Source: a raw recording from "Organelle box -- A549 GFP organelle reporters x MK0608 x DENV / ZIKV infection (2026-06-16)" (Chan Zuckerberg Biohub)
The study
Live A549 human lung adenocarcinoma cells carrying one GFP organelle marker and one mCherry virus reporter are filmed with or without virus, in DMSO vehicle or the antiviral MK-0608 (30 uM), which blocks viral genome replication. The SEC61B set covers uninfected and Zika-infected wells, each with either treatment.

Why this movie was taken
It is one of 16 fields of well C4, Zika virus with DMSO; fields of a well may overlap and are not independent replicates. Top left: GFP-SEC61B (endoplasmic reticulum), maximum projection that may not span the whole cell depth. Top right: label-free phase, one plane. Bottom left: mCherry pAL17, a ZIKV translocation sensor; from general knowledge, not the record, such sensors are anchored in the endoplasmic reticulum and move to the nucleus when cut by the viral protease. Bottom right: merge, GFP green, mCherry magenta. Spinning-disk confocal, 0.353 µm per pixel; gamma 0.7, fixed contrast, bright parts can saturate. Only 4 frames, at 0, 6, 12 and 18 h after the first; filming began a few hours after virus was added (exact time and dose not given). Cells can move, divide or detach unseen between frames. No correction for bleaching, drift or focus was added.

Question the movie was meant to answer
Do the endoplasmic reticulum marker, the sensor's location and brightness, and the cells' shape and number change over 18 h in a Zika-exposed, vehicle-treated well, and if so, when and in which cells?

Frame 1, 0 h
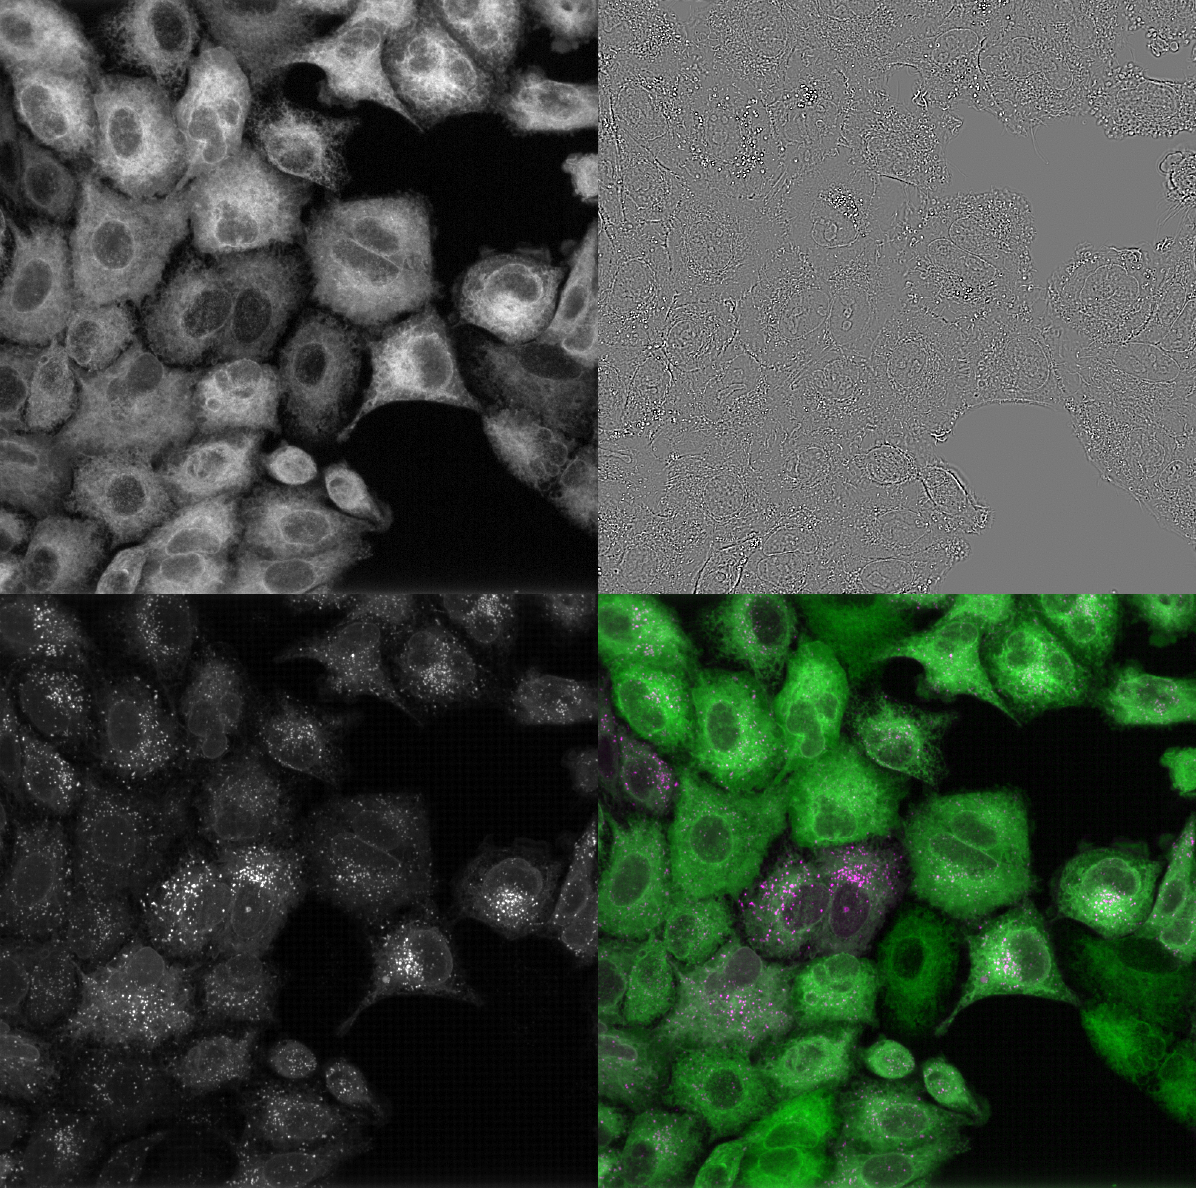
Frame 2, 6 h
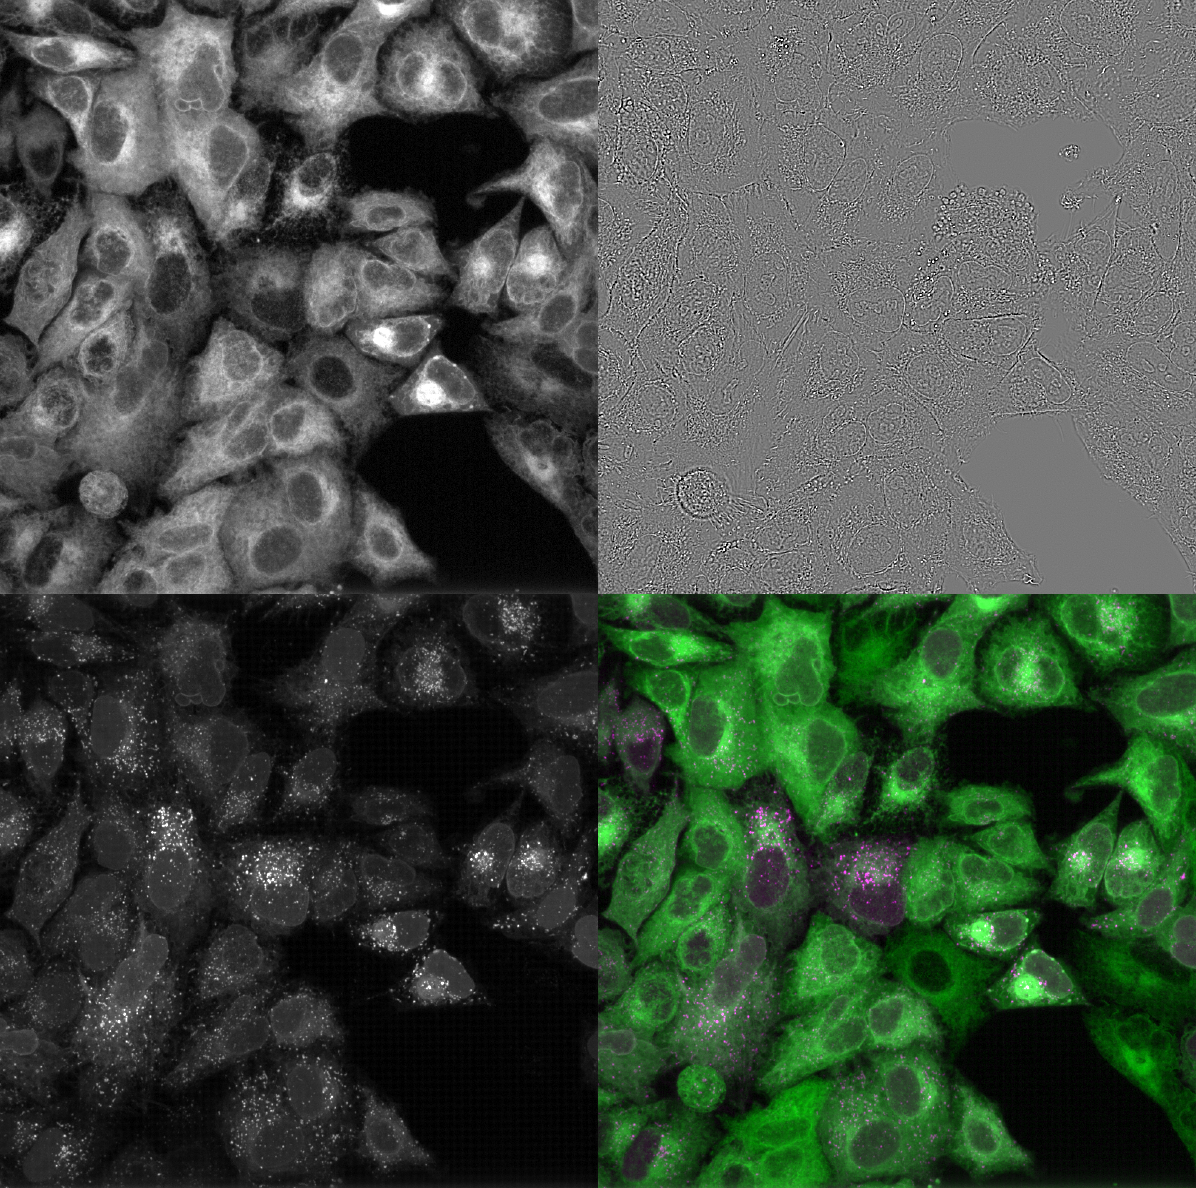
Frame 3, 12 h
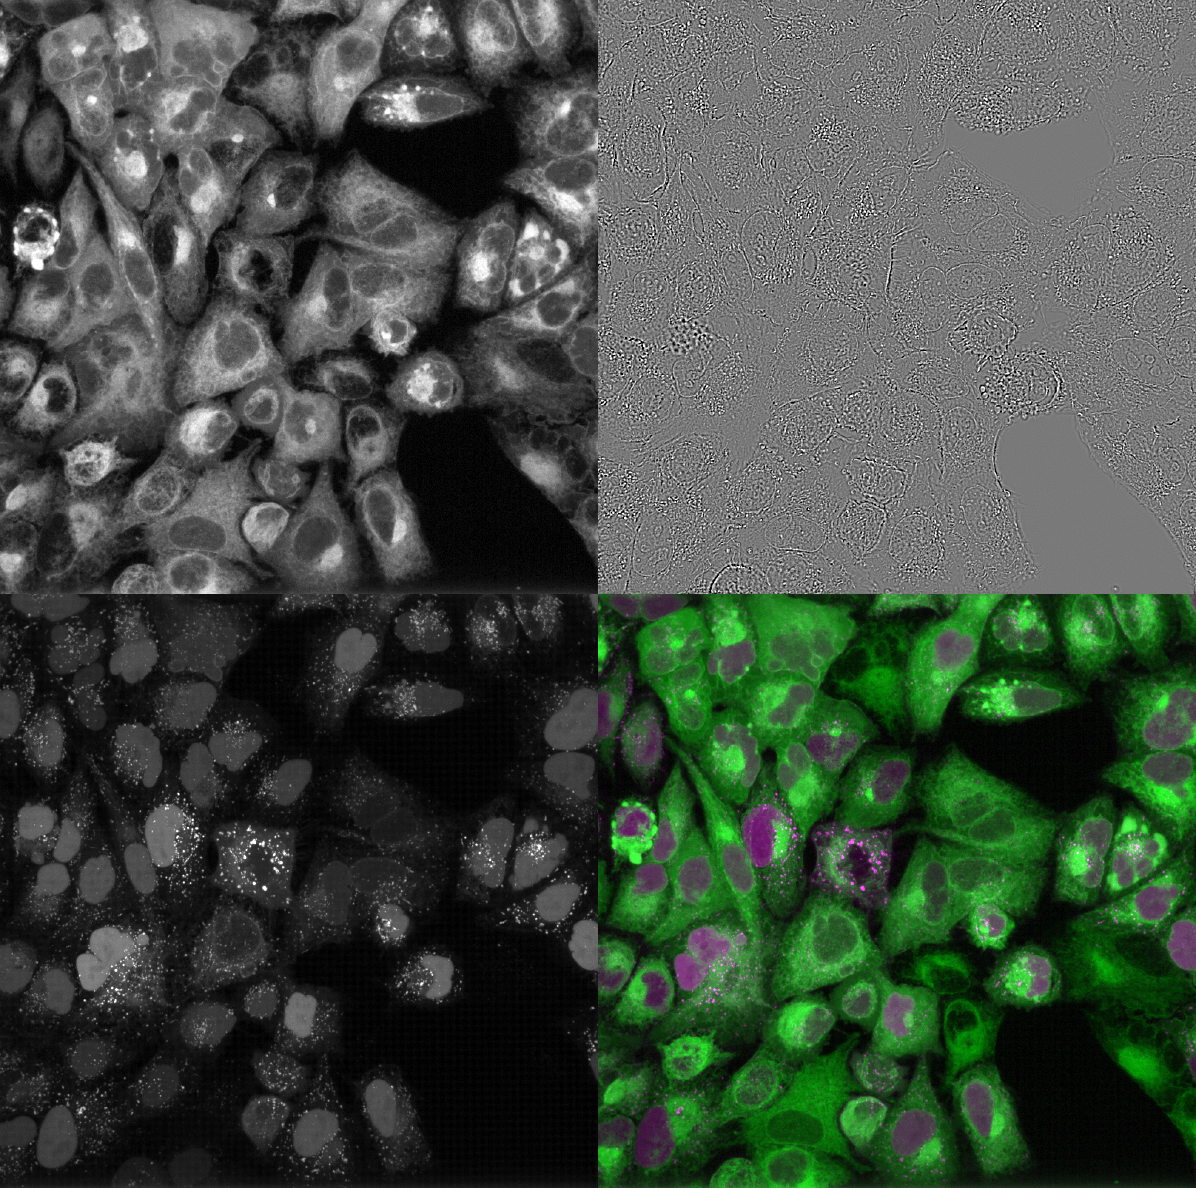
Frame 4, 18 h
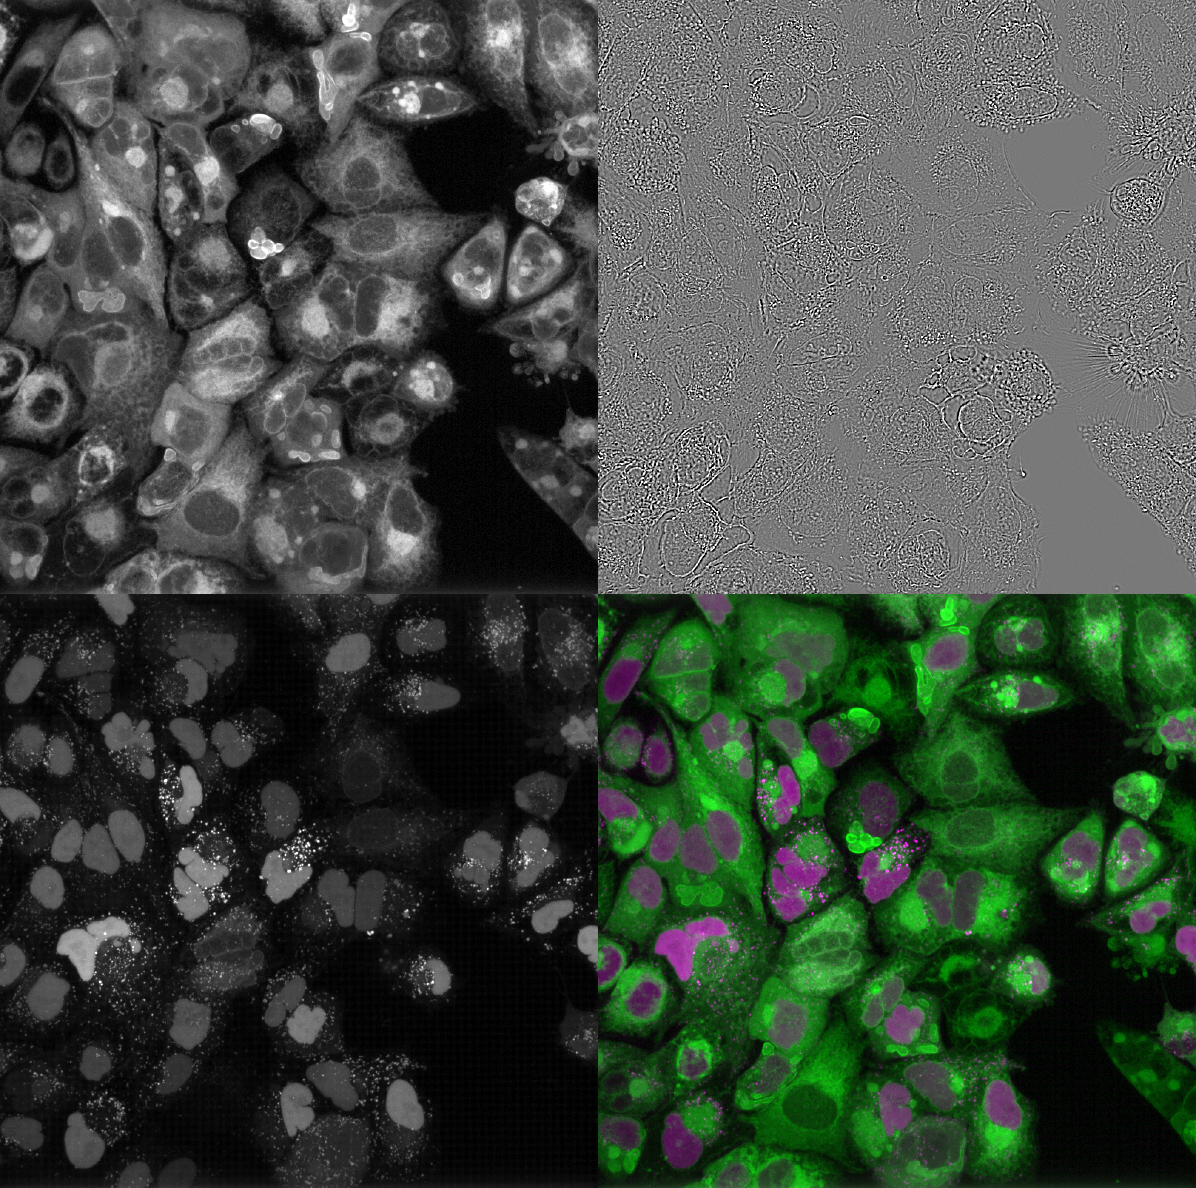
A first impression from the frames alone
Smooth, bright-rimmed SEC61B lobes and loops, distinct from the juxtanuclear masses. Seen: at 18 h clusters of coin-like or looped bodies with bright SEC61B rims lie to one side of the nucleus or along the cell margin, often in cells with filled nuclei and sometimes without an adjoining dense mass. They are scarce at 12 h and were not seen in the uninfected comparison fields. Inference: they could be dilated cisternae, whorls or stacked ER made from excess membrane late in infection, with SEC61B overexpression helping. They may be a separate late ER product rather than replication compartments, because they do not sit in the nuclear dent.

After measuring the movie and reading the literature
Smooth bright-edged ER bodies in late Zika infection
Eighteen hours into filming, all three fields opened from one Zika-infected well, but neither of two uninfected fields, contained cells with smooth, bright-edged bodies mostly 3-5 micrometres wide that carry an endoplasmic reticulum marker; swollen or whorled reticulum, both already known, is the likeliest identity but was not tested.

First, what could not be tested: no luminal ER marker, electron microscopy, z-slices or viral stain is available, so what the bodies are and what causes them is inference. There is one well per condition, and counts are unblinded.

What is seen is solid. At 18 h smooth bodies with a crisp SEC61B rim appear in 3 of 3 Zika vehicle fields and 0 of 2 uninfected fields. The one MK-0608 field has about two clear bodies plus a rod, and by then also shows filled nuclei and ER masses. About ten cells carry them in the main field. Of 18 hand-picked bodies, 17 are 2.5-5.3 um wide, 16 have a rim brighter than the inside, and 15 fall below the sensor level of filled nuclei, so they are not nuclear fragments. Many have a matching outline and granule-poor interior in phase. An automatic rim count did not separate conditions: one uninfected field equals MK-0608, and exceeds the main field at a middle setting.

Could the projection make them? It cannot create the phase outlines. It can brighten the inside of a hollow sac and can lay blebs above a cell over its interior. Rimmed blebs do occur on dying cells, and one main-field cluster sits at its cell's edge. In at least two of six enlarged groups the lobes lie inside the cell outline or against the nucleus.

Swollen sacs (45%) and whorled or stacked ER (35%) are close rivals. Smooth interiors and mutually flattened shapes favour sacs. Against them, the inside is brighter than the surroundings in 18 of 18, and 15 of 18 rims exceed the upper range of nuclear envelopes, which favours layered membrane. Published stress whorls are oval GFP-Sec61beta rings up to 5 um, and the same paper shows spherical swelling when whorl formation is blocked.

The first reader's idea that lobes are separate from the juxtanuclear masses is undecided. At 5 of 9 sites a 12 h mass is smaller, dimmer or gone when lobes appear; at 2 of 9 no earlier mass is seen in the crop. Lying outside the nuclear dent does not exclude viral replication.

The nearest opened papers are the whorl study (PMC8026990) and a Zika ER review describing dilation, lamellae and ER-derived vacuoles; late virion-free whorls are known for tick-borne encephalitis virus. What remains new is only a live, time-staged SEC61B example in A549 cells.

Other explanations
1. ER whorls or stacked ER, about 35%. For: rims above nuclear-envelope levels in 15 of 18, nested bodies, size and shape like published GFP-Sec61beta ER rings. Against: clear interior in phase and flattened, pressed shapes; layers not resolvable at 0.353 um per pixel.
2. Surface blebs or vesicles trapped over or under neighbours, about 15%. For: rimmed blebs exist on dying cells (main 18 h right margin, C4_4 12 h, in the C4_4 gap, C4_9 at 0 h), and the main cluster near x262,y243 lies at its cell's edge. Against: in at least 2 of 6 enlarged groups (C4_4 x345,y395; C4_9 x395,y460) lobes lie inside the phase outline or against the nucleus. Not excluded for every lobe.
3. Nuclear lobes or micronuclei, under 5% for the bright-filled lobes: 15 of 18 are below nuclear sensor levels. Dark-centred rims elsewhere often are nuclear lobes.
4. SEC61B overexpression alone, about 5%: 0 of 2 uninfected fields show lobes, and overexpression did not increase whorls in NRK cells. Levels were not matched per cell, so a contribution remains possible.
5. Focus, saturation or display, under 3%: at most 0.42% of pixels saturate and phase shows the outlines.

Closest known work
Nearest opened: PMC8026990 (passages). ER stress makes oval GFP-Sec61beta 'ER rings' up to 5 um, shown by electron microscopy to be multilayered whorls; blocking PERK or COPII gives swollen spherical ER instead; it cites whorls in herpes simplex infection. Same: marker, size, outline. Differs: drugs, NRK cells, ultrastructure shown, no Zika.
PMC6971992 (review, passages): Zika causes ER expansion with proliferating lamellae, dilated lumen, collapsed cisternae, and ER-derived vacuoles with paraptosis-like death (citing Monel 2017, not opened). Differs: no live SEC61B lobes in the passages read.
PMC4466586 (passages): tick-borne encephalitis virus in human neurons; late large ER whorls lacking virions. Differs: virus, cells, days.
PMC10754076 (passages): live Zika ER imaging in HeLa, clusters converge into perinuclear replication compartments; resembles the masses, not the lobes.
PMC7708840 (passages): Sec61beta-GFP in Zika-infected U87; dense crescent matrix, no lobes in the passages read.
PMC9640912 (passages): ER-anchored DENV reporter; nuclear signal correlates with ER intensity.
PMC8435300 and PMC3480448: abstracts only.
Left as new: only a live, time-staged example in A549 with SEC61B beside a translocation sensor.

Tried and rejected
Automatic ridge counting: ran (a check failed on a software error) but marks nuclear envelopes, mitoses and masses and does not separate conditions, so it is not used as support. Nuclear fragments: rejected for 15 of 18 lobes by the sensor. Several crops missed their targets and were redone. Rim brightness could not settle single versus multiple membranes: the nuclear-envelope values come from other cells in a projection, and the measured lobes were chosen for clarity.

